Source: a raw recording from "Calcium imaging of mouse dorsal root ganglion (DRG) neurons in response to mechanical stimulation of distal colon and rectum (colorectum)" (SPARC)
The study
Colorectum, spinal nerves and attached dorsal root ganglia (DRGs, T12 to S1) are kept alive ex vivo in warm Krebs solution. The colorectum is distended, sheared by fluid flow or perfused with chemicals while a whole DRG is filmed, to characterise colorectal sensory neurons and locate them among the ganglia.

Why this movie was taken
It is one of many recordings made across ganglia, stimuli and animals, not chosen for what it shows, so it may be uneventful. It films the T13 DRG of a 15.5-week female, saline group. VGLUT2 sensory neurons express GCaMP6f (brighter when calcium rises); only a small share of a ganglion's neurons serve the colon. The stimulus, inferred from the file name, is probably graded distension (15 to 60 mmHg); onset times are not recorded. "lyr2" may mean a focal layer (unsure). Widefield, 175 frames, 0 to 34.8 s, one in 12 of 2100 kept, so brief events can be missed; the record's frame rate and pixel size do not fit this file, and scale is unknown. Top: fluorescence as deposited, reduced in size. Bottom: same field aligned, each spot's rise over baseline relative to its surroundings (black none, white 4%), lightly smoothed; it hides field-wide changes, and movement, focus shifts, debris or dust can light it up.

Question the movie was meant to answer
Do any neurons in this ganglion change calcium during the recording, and if so which, when and for how long?

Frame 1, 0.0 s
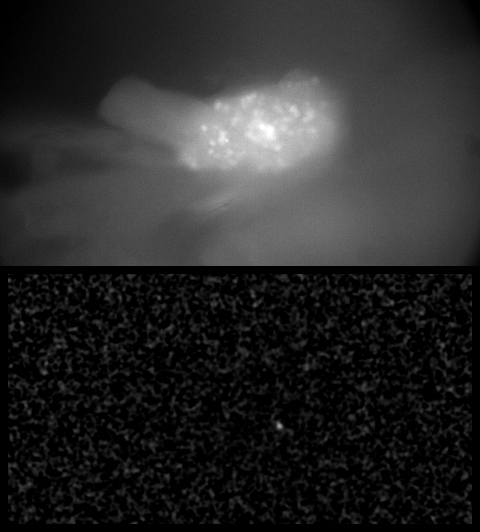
This is a thoracic dorsal root ganglion, T13, kept alive with its nerves and the colorectum. The ganglion packs together the cell bodies of sensory neurons, each sending one axon branch to the periphery and another to the spinal cord. Distending the gut should open mechanically gated channels in colorectal endings; spikes then travel along the axon and, if they invade the soma, open voltage-gated calcium channels. GCaMP6f in VGLUT2 neurons reports that calcium entry, so a responding colonic neuron should stand out from neighbours that serve skin, muscle or other viscera.

At the start, many somata show as bright round spots within the ganglion, with a brighter cluster near its middle, while a blunt trunk, probably a root or nerve, emerges from one end. This standing brightness reflects indicator expression, resting calcium and depth in widefield, so it does not identify active cells. The change map is almost all noise, except for one compact, cell-sized spot inside the ganglion near its lower margin, just below the bright cluster. One neuron may therefore already have raised calcium, either spontaneously or because the stimulus had begun; a single frame cannot exclude a small focus shift or dust. A decay or repeated rises would favour a neuron.

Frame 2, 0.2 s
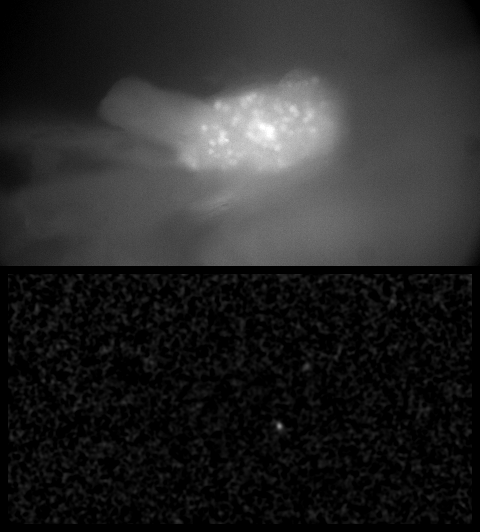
The candidate neuron near the ganglion's lower margin still holds its raised GCaMP6f signal, in the same place and at about the same strength. Persistence makes random camera noise less likely, but 0.2 s is too short to separate calcium from a fixed artefact. GCaMP6f typically takes a few hundred milliseconds or more to fade after a burst of spikes, and the map's smoothing can also carry signal between frames.

A second, much weaker cell-sized spot now stands out near the opposite, upper margin, among other labelled somata. It was already faintly present at 0.0 s and is clearer mainly because the background flicker has dropped, so I would not call it a new response. If both are neurons, they could be independently active or share an input; their timing cannot yet tell. The other somata show no distinct rise, so there is no sign of a widespread response.

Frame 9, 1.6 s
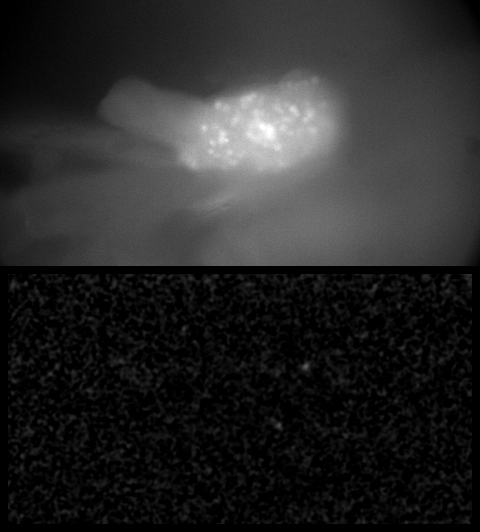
The lower neuron is probably clearing calcium after activity that began before or at the start of filming. Its GCaMP6f signal falls smoothly over about a second and a half, to roughly half its starting level by 1.6 s, with no new peak in the frames kept. That decline in one cell-sized spot fits calcium being pumped out and buffered while the indicator releases it, and makes a fixed dust particle less likely. Because the rise was missed, neither its trigger nor its full duration can be measured.

The upper neuron does the opposite: after dipping, its signal strengthens from about 0.8 s to a peak near 1.4 s and now slightly exceeds the lower one. This may be a small calcium rise from a few spikes, so the two cells do not share one time course. The tissue holds nearly still here, so a shift brightening one spot while dimming the other is unlikely, though the upper change is small. No other soma stands out clearly, so there is still no ganglion-wide recruitment, nor evidence that distension has begun.

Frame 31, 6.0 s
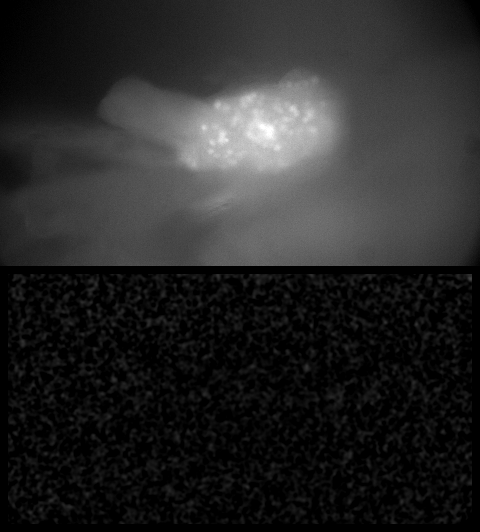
A third neuron fires briefly, and the lower one rises a second time. The new cell (the inner neuron) sits among labelled somata between the bright cluster and the upper margin. Its GCaMP6f signal climbs from near noise at 1.4 s to a peak at 2.0 s, loses half by about 2.7 s and reaches noise near 4 s. A quick rise and slower fall is what a short burst of spikes gives. The lower neuron holds about half its opening level, climbs again at 3.2 s and is lost by 3.8 s, so a few further spikes probably prolonged its calcium. The upper neuron peaks near 2.6 s and again at 5.0 s, and is faint by 6.0 s.

The trunk shows a broad bright patch beside a deficit at 2.2 to 3.0 s, but its outline does not move relative to the ganglion. Dust on the optics explains that better than axonal calcium or trunk movement. At about 5.0 s the whole tissue does slip, by a small fraction of a soma's width, around the upper neuron's second peak. The gut may have pulled on it as pressure changed, but one slip cannot show that.

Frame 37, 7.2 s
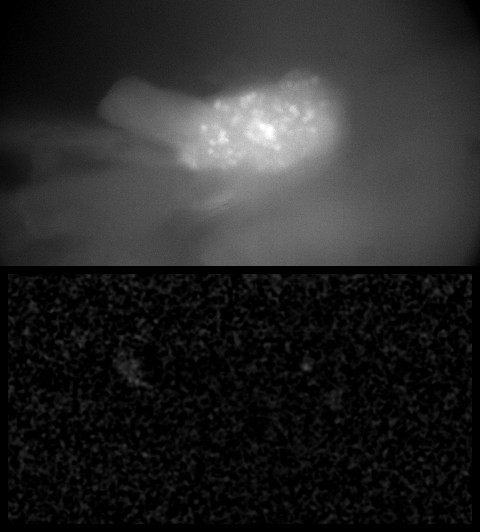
The ganglion stays mostly quiet, with only the upper neuron perhaps raising calcium slightly. Its signal never quite left at 6.0 s; it strengthens from about 6.6 s to a modest peak at 7.2 s. That slow, weak swell could be a few spikes, but this spot tends to be brighter when the tissue lies in its early position, so part of its signal may come from position rather than calcium.

The trunk's broad patch returns faintly at 7.0 s and clearly by 7.2 s. The trunk's edges stay fixed relative to the ganglion, so this is probably the same dust-like pattern; its coincidence with the upper spot says little about shared movement or shared spiking. A weak, diffuse brightening near the ganglion's far end, present from about 6.2 s, is also wider than a soma and may be optical, although calcium in a deeper, blurred neuron is possible. The lower and inner neurons are at baseline, and nothing suggests recruitment after the small slip at 5.0 s.

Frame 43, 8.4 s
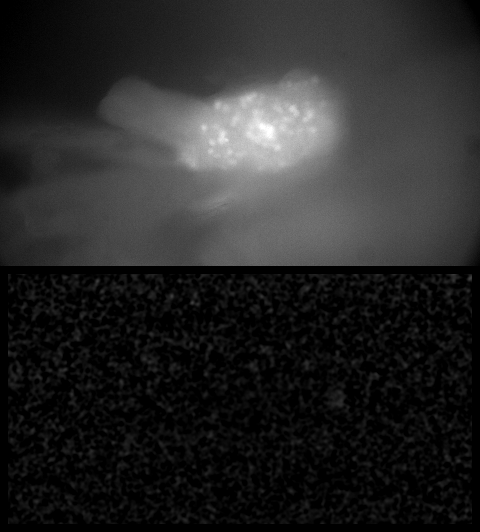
The ganglion settles to a quiet baseline, with no clear new calcium rise in any soma. The upper neuron's weak signal holds to about 8.0 s and then falls, a slow fade that fits calcium clearing after a few spikes, although its dependence on tissue position leaves that uncertain. The trunk's patch shrinks at 7.8 s and is lost by 8.2 s. The trunk itself has not moved relative to the ganglion, so this is probably a fading optical pattern rather than tissue relaxing, and it offers no evidence about axonal activity.

The weak brightening near the ganglion's far end outlasts both and is the only distinct signal left at 8.4 s. It is diffuse and wider than a labelled soma, so an optical cause or slow focus drift is likely, while out-of-focus calcium in a deeper neuron remains possible. The lower and inner neurons stay quiet, and there is no recruitment pointing to distension.

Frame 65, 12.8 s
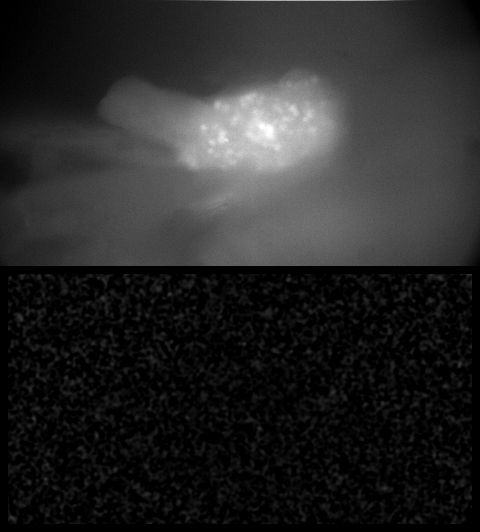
A neuron at the upper margin now fires short, separate calcium transients. Its compact spot flickers at 8.6 s, peaks at 9.8 s and again at 11.0 s, each time rising within about 0.4 s and falling away in under a second. In other ex vivo DRGs GCaMP6f resolves single spikes and returns to baseline within 1 to 2 s [PMC6513768], so each event needs only one or a few spikes. The upper neuron, a different cell nearer the far end, also rises abruptly at 10.2 s and fades by about 11.4 s. The two peak at different times, which argues against one movement lighting both.

At 11.6 s the whole tissue slips again in the same direction as at 5.0 s, having crept partly back in between. Two similar slips 6.6 s apart could mark pressure steps in the gut, but no soma brightens with this one. The far-end patch, clearest near 9.6 to 10.6 s, is broad and weak and may be optical. The lower and inner neurons remain at baseline, so activity is sparse and not linked to the slips.

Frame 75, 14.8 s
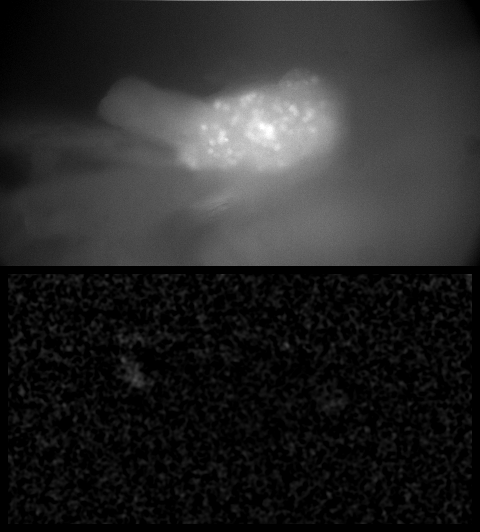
The ganglion is quiet after its second slip, until the margin neuron probably fires again. No soma stands out from 12.8 to 14.4 s; the margin neuron's spot then returns at 14.8 s, in the place of its 9.8 and 11.0 s transients. Recurrence at one soma-sized site suggests the same cell spiking again, although its fall is not yet seen.

The trunk's patch is weak at 13.2 to 13.4 s, absent by 13.8 s and strong at 14.8 s, with a second band near the upper edge. The trunk keeps its position relative to the ganglion, and the bands lie inside it rather than along its steep edges, where sliding would show first. A dust-like pattern on the optics is therefore likelier than rocking or axonal calcium. The margin neuron's earlier transients came without it, so their pairing at 14.8 s may be chance. The far-end brightening persists weakly. The lower and inner neurons stay at baseline, with no recruitment suggesting distension.

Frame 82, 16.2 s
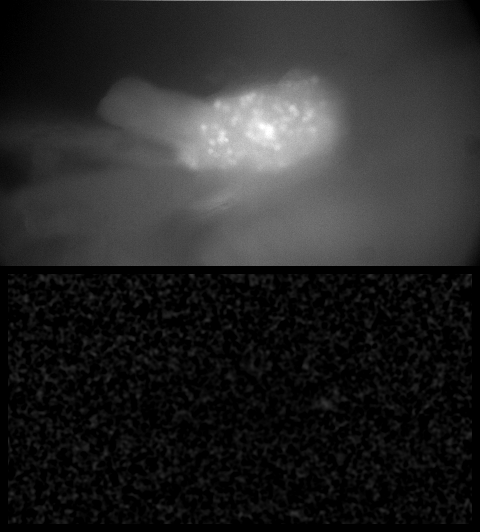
The margin neuron completes another short calcium transient. Its signal peaks at 15.0 s, has dropped by about a third at 15.2 s and is near noise by 15.8 s, a fast rise and slower fall that fit one or a few spikes followed by clearance.

The trunk's patch and upper band strengthen to 15.0 s beside a smooth deficit and are gone by 15.6 s. Such paired gain and loss argues against calcium in axons, which would only add signal. It is not recoil of the trunk either, because the trunk's outline stays in step with the ganglion throughout; dust on the optics remains the likeliest source. The far-end brightening outlasts it, still wider than a labelled soma, so it could be optical or come from a deeper, blurred neuron. The upper neuron is just becoming visible again at 16.2 s. There is still no wider recruitment.

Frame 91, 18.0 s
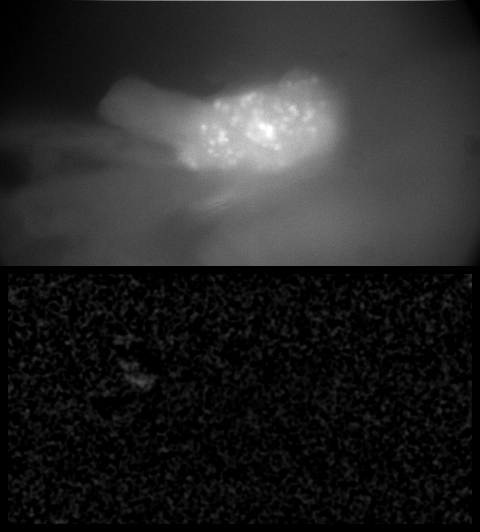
Several neurons near the upper margin brighten weakly, one after another, rather than together. The upper neuron peaks near 16.6 s; a second cell, the far-margin neuron, near the upper margin toward the far end, near 17.0 s; and the margin neuron near 17.4 s. Each is weak, close to the limit of what noise in the ganglion produces, but the staggered order fits separate small calcium rises better than one shift. Because the tissue creeps slowly over the same second, position could contribute.

At 18.0 s the whole tissue slips a third time, 6.4 s after the last slip and in the same direction. In a shear-flow recording of this ganglion no such slips occur, whereas two other distension recordings show them with similar spacing, so they probably mark pressure steps pulling on the attached nerves. No soma brightens clearly at the slip. The trunk's bright and dark strips swap between 17.4 and 18.0 s; that excludes a simple axonal calcium rise, but the trunk does not move against the ganglion, so it is probably optical. The far-end brightening fades by 17.6 s. The lower neuron stays at baseline.

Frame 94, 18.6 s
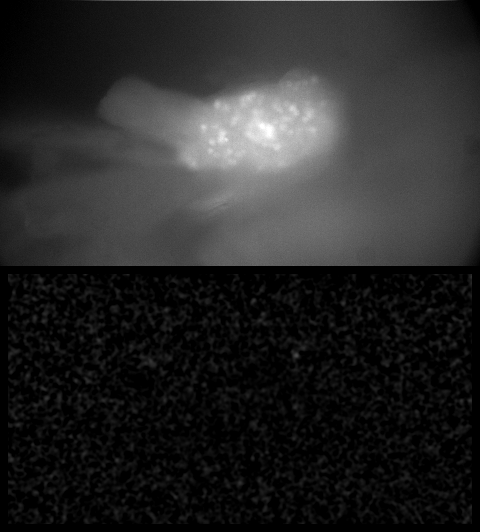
The far-margin neuron probably raises its calcium just after the third tissue slip. Its compact, soma-sized spot begins to show at 18.4 s and is clear at 18.6 s, at the same site that brightened weakly at 17.0 s. A few spikes would be enough. The tissue has held its new position since about 18.4 s, and the spot is still growing, so a simple position effect is less likely. If the slip marks a pressure step, the timing would suit a response to distension, but one weak rise after one slip cannot establish that, and the 17.0 s signal came before it.

The trunk's bright patch and deficit weaken by 18.2 s and are nearly gone by 18.4 s. They appear and vanish without the trunk moving against the ganglion, so they say nothing about axons or recoil. The lower and inner neurons stay at baseline, and there is no wider recruitment.

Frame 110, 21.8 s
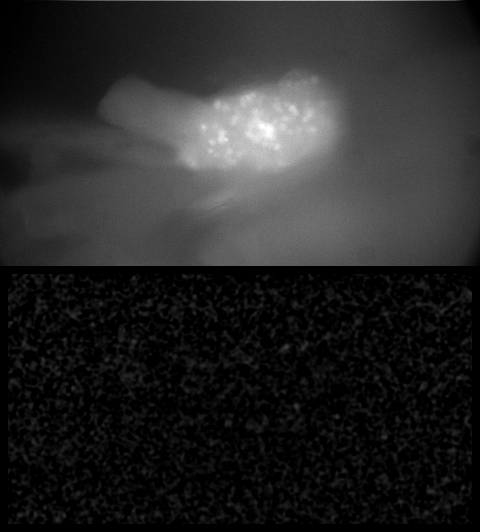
The far-margin neuron clears a brief calcium transient, and the margin neuron then fires again. The far-margin signal stays near its 18.6 s peak at 18.8 s, is weaker at 19.2 s and is close to noise by about 19.8 s. Roughly a second of decay is what a few spikes would leave, since GCaMP6f in DRG somata usually recovers within 1 to 2 s [PMC6513768]; single-frame noise would not fade so smoothly. The margin neuron rises abruptly at 21.4 s, peaks at 21.6 s and is already weakening at 21.8 s. A second weak spot nearby and faint patches in the lower ganglion at 21.8 s are too slight to interpret.

The trunk pattern is strong at 19.0 to 19.4 s, reversed at 20.0 to 21.0 s and faint again by 21.8 s, while the tissue holds still in the position it took at 18.0 s. Pattern and tissue position are therefore unrelated, which argues against rocking. If that position marks a pressure step, the step continues without recruiting many neurons.

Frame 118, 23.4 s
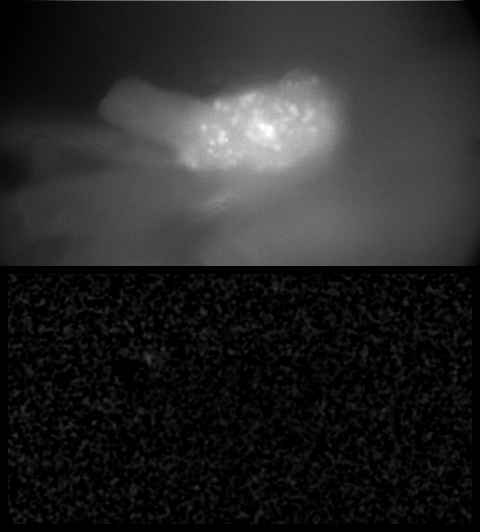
The margin neuron fires its clearest transient so far. Its spot, still weakly lit from the 21.6 s event, jumps at 22.4 s, peaks at 22.6 s and is near noise by 23.2 s. The renewed rise within a second, at one soma-sized site, fits a second spike or short burst adding calcium before the first had fully cleared. Its transients have come with and without the trunk pattern and at several tissue positions, so movement is a poor explanation.

The tissue starts creeping back from about 22.8 s, after the transient had peaked, as it did late in the earlier steps; pressure in the gut may be easing. The trunk's bright patch is strong at 22.2 to 22.4 s, nearly gone by 22.8 s and reversed by 23.4 s, still without the trunk moving against the ganglion, so it remains probably optical. The lower, inner and far-margin neurons stay quiet.

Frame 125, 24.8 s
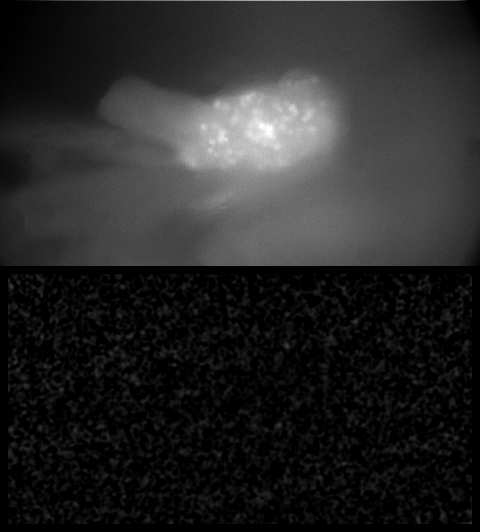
The margin neuron fires once more, and the tissue then makes its largest slip yet. The neuron's signal rises from 24.0 s, peaks at 24.4 s and is weaker at 24.8 s, in the same place as its 22.6 s transient. It began before the slip, so the slip did not cause it; spontaneous spiking is the simplest reading, though a lingering effect of pressure is possible.

The slip comes between 24.4 and 24.6 s, 6.6 s after the third and in the same direction. Four steps, the last the largest, would suit the rising series 15, 30, 45 and 60 mmHg used in the published version of this preparation [PMC6513768], so the highest pressure has probably begun. The lower neuron, quiet since about 4 s, becomes faintly visible at 24.8 s; a movement effect is possible this close to the slip. The trunk pattern strengthens to 23.8 s and is gone by 24.4 s, before the slip, again showing that it is not driven by tissue movement. Wider recruitment is still absent.

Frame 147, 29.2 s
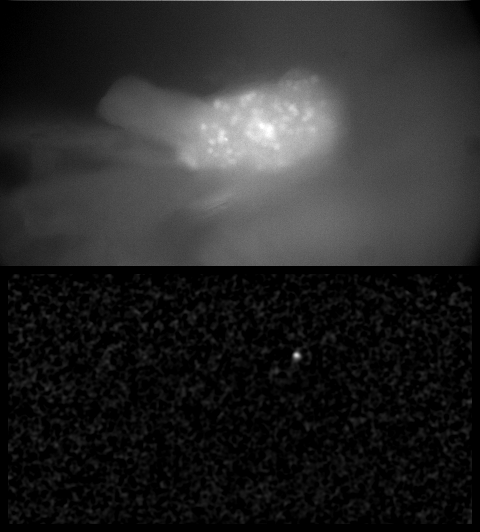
Two neurons brighten together just after the large slip, and a third then begins a long calcium climb. The lower neuron, in exactly its opening place, and the inner neuron rise at 24.8 to 25.0 s, peak at 25.2 to 25.4 s and decay to near noise by about 28 and 27 s. Shared onset within 0.4 s of a probable pressure step suggests common drive. The slip could exaggerate it, but both signals decay while the tissue holds its new position, which a position artefact would not do. The inner neuron fires again from 28.2 s, peaking at 28.6 s, with no new slip, so it is not tied to steps.

The far-margin neuron, which fired briefly at 18.6 s, emerges from 27.2 s, holds a plateau from 28.0 to 28.8 s and climbs steeply by 29.2 s. Two stages suggest two bouts of spiking rather than one spike. It starts over two seconds after the slip, so distension is possible but not tightly timed. The trunk pattern at 25.4 to 26.0 s starts after the paired rise.

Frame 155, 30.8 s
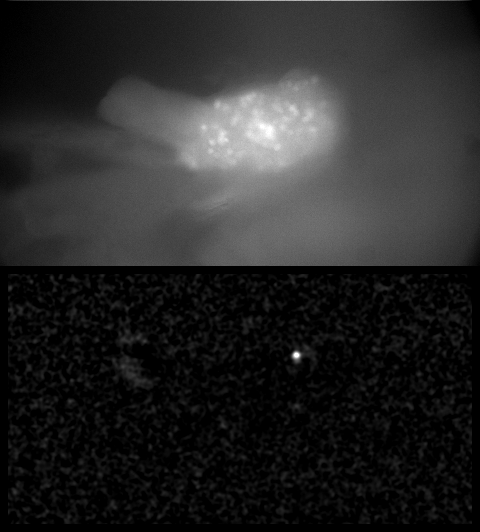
The far-margin neuron reaches the peak of the largest calcium response of the recording. Its GCaMP6f signal climbs steeply from 29.0 s to a peak at 30.4 s, about 6% above its immediate surroundings, and has barely fallen by 30.8 s. A single spike would usually clear within 1 to 2 s [PMC6513768], so repeated firing is probably keeping voltage-gated calcium entry ahead of clearance. The map clips at the peak and understates it.

The tissue springs back between 29.4 and 30.4 s, about five seconds after the large slip, so the probable highest pressure step has just ended. The steep climb began before that release and the peak came after it, so calcium does not follow pressure closely; after-discharge or firing unrelated to the gut would both fit. Movement cannot account for it, because the signal stays bright once the tissue has returned. The inner neuron's 28.6 s transient fades to noise by about 30.4 s. The trunk pattern at 30.8 s leaves the neuron unchanged, and a faint halo beside it is too weak to assign.

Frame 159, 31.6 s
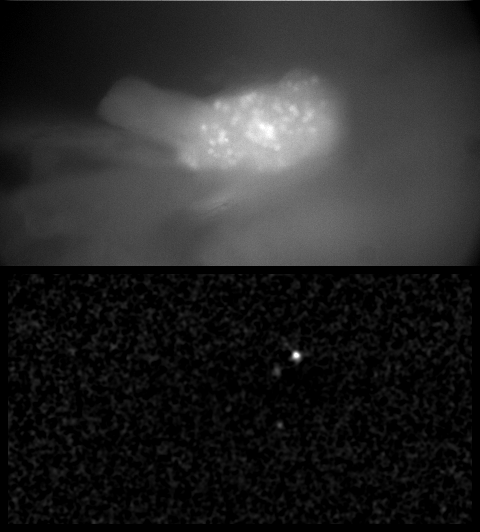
The far-margin neuron keeps its calcium high, more than four seconds after its signal emerged, so it is probably still firing repeatedly. Its GCaMP6f signal changes little from 30.8 to 31.6 s, while the trunk pattern fades by 31.2 s without affecting it.

The lower and inner neurons now fire together again. The lower one emerges at its opening position at 31.4 s and strengthens at 31.6 s; the inner one, beside the far-margin neuron on its trunk side, rises steeply over the same two frames. At 25.0 s they also rose together, just after the large slip, but this time the tissue has already returned and is still. A shared onset without movement makes a shift artefact unlikely and points to real calcium rises. Common input could explain the pairing, yet each has also fired alone, so coincidence between two active cells remains possible. No pressure step is apparent at this moment, which weakens distension as the cause.

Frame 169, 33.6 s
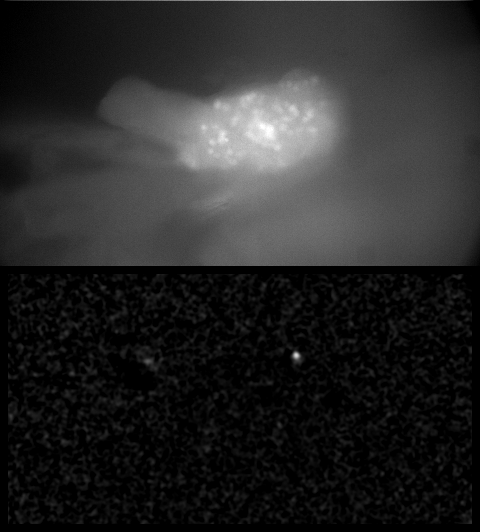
The far-margin neuron is now clearing calcium, slowly. Its GCaMP6f signal is clearly lower by 32.0 s and falls further from 33.0 to 33.6 s, to about two thirds of its 30.4 s peak. The fall was gradual while the signal was near the map's ceiling, so it was hard to see at first. Slower firing would let pumps and buffering outpace calcium entry. The trunk pattern at 33.0 to 33.6 s does not explain it, because the decline began earlier.

The two paired transients run their course. The inner neuron peaks at 31.8 s, loses about half by 32.5 s and is at noise by 33.6 s. The lower neuron peaks at 32.0 s and fades more slowly, still just detectable at 33.6 s. Fast rises with decays of one to two seconds fit calcium from brief spiking, cleared at different rates or followed by extra spikes in the lower cell. The margin neuron flickers weakly near 32.8 s. No new slip accompanies any of this, so the activity continues without an evident pressure change.

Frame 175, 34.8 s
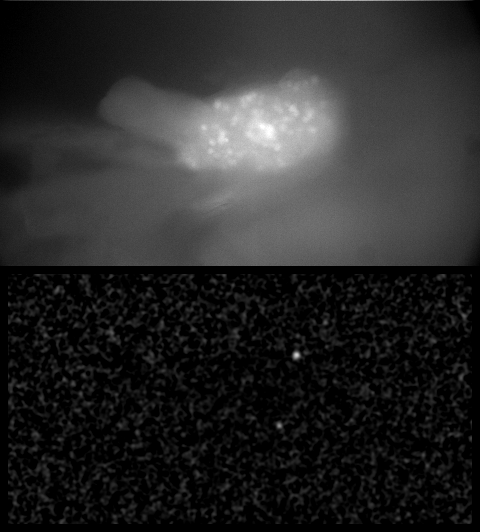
The far-margin neuron still holds raised calcium when filming ends, more than seven seconds after its signal emerged. Its decline stops at about 34.0 s and the signal recovers slightly by 34.6 s, at roughly 3 to 4% above its surroundings, so continued firing probably holds calcium there; its full duration is unknown. The trunk pattern comes and goes without affecting it.

The lower neuron fires again. After reaching baseline by 34.0 s, it reappears in its opening place at 34.6 s and is strong at 34.8 s, nearly as bright as at 0.0 s. Noise rises in the last frame, but this spot stands far above it. Its decay is not filmed.

Overall, a few neurons fire in this ganglion: one large, sustained response, repeated brief transients in the lower, inner and margin neurons, and weaker rises in the upper neuron. The two paired events came once just after a probable pressure step and once without one, so distension may contribute, but ongoing spontaneous firing explains much of this activity.

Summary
The T13 ganglion houses sensory neuron somata whose axons link periphery and spinal cord. Spikes that invade a VGLUT2 soma open voltage-gated calcium channels, and GCaMP6f brightens. Here a handful of somata did so, repeatedly. A lower-margin neuron began with raised calcium (0.0 s), rose again at 3.2 s, was lost by 3.8 s, and fired anew at 25.0, 31.6 and 34.8 s. An inner neuron, between the bright cluster and the upper margin, fired at 2.0, 25.0, 28.6 and 31.6 s. A margin neuron gave brief transients, clearest at 9.8, 11.0, 15.0, 22.6 and 24.4 s. A far-margin neuron fired briefly at 18.6 s, then rose from 27.2 s to a peak at 30.4 s, about 6% above its surroundings, and declined by about a third but stayed raised at 34.8 s. The whole tissue slipped slightly at 5.0, 11.6, 18.0 and 24.6 s and returned at about 29.6 s, probably marking four pressure steps. The trunk's swapping bright and dark bands are probably optical: its outline did not move against the ganglion.

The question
Yes. At least four neurons probably change calcium. The far-margin cell is surest: from 27.2 s to beyond the end, over 7 s (clear at 29.2 and 34.8 s, absent at 27.0 s). The lower cell is active at 0 to 3.6, 24.8 to about 28, 31.4 to about 33.8 and from 34.6 s; the inner cell at 1.6 to about 3.5, 25.0 to about 27, 28.2 to 30 and 31.4 to about 33 s. The margin cell's transients last about a second each. An upper cell is active mainly before 11 s, but its signal partly follows tissue position. Small, slow or field-wide changes could be missed. Distension sensitivity is not established: pressure times are only inferred, the lower and inner cells also fire outside the steps and in a shear recording, and the far-margin response is not seen in two other distension recordings of this ganglion, which may lie at different focus. Colonic identity is untested.

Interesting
1. The lower and inner neurons rise together twice, just after the largest slip (25.0 s) and with the tissue still (31.4 to 31.6 s), yet each also fires alone. Common gut input, coupling or coincidence could explain this. I am fairly sure of the timing, not its cause. Repeated distensions with recorded pressure, then cutting or blocking the nerve with lidocaine, would separate these.

2. The prominent bright cluster near the ganglion's middle shows no distinct rise, and no responder lies within it. Standing brightness may reflect expression, depth or raised resting calcium rather than activity. I am moderately sure, because widefield blur can dilute small rises. High-potassium challenge and confocal imaging would show which cells can respond.

3. The slips recur every 6.4 to 6.6 s and resemble those in two other distension recordings, but are absent from a shear recording. They may time the 15, 30, 45 and 60 mmHg steps of 5 s used in the published preparation [PMC6513768]. Gut contraction is a weaker explanation, because that bath contains nifedipine. I am fairly sure they follow distension, less sure of the pressures. Recording pressure with the images would settle it.

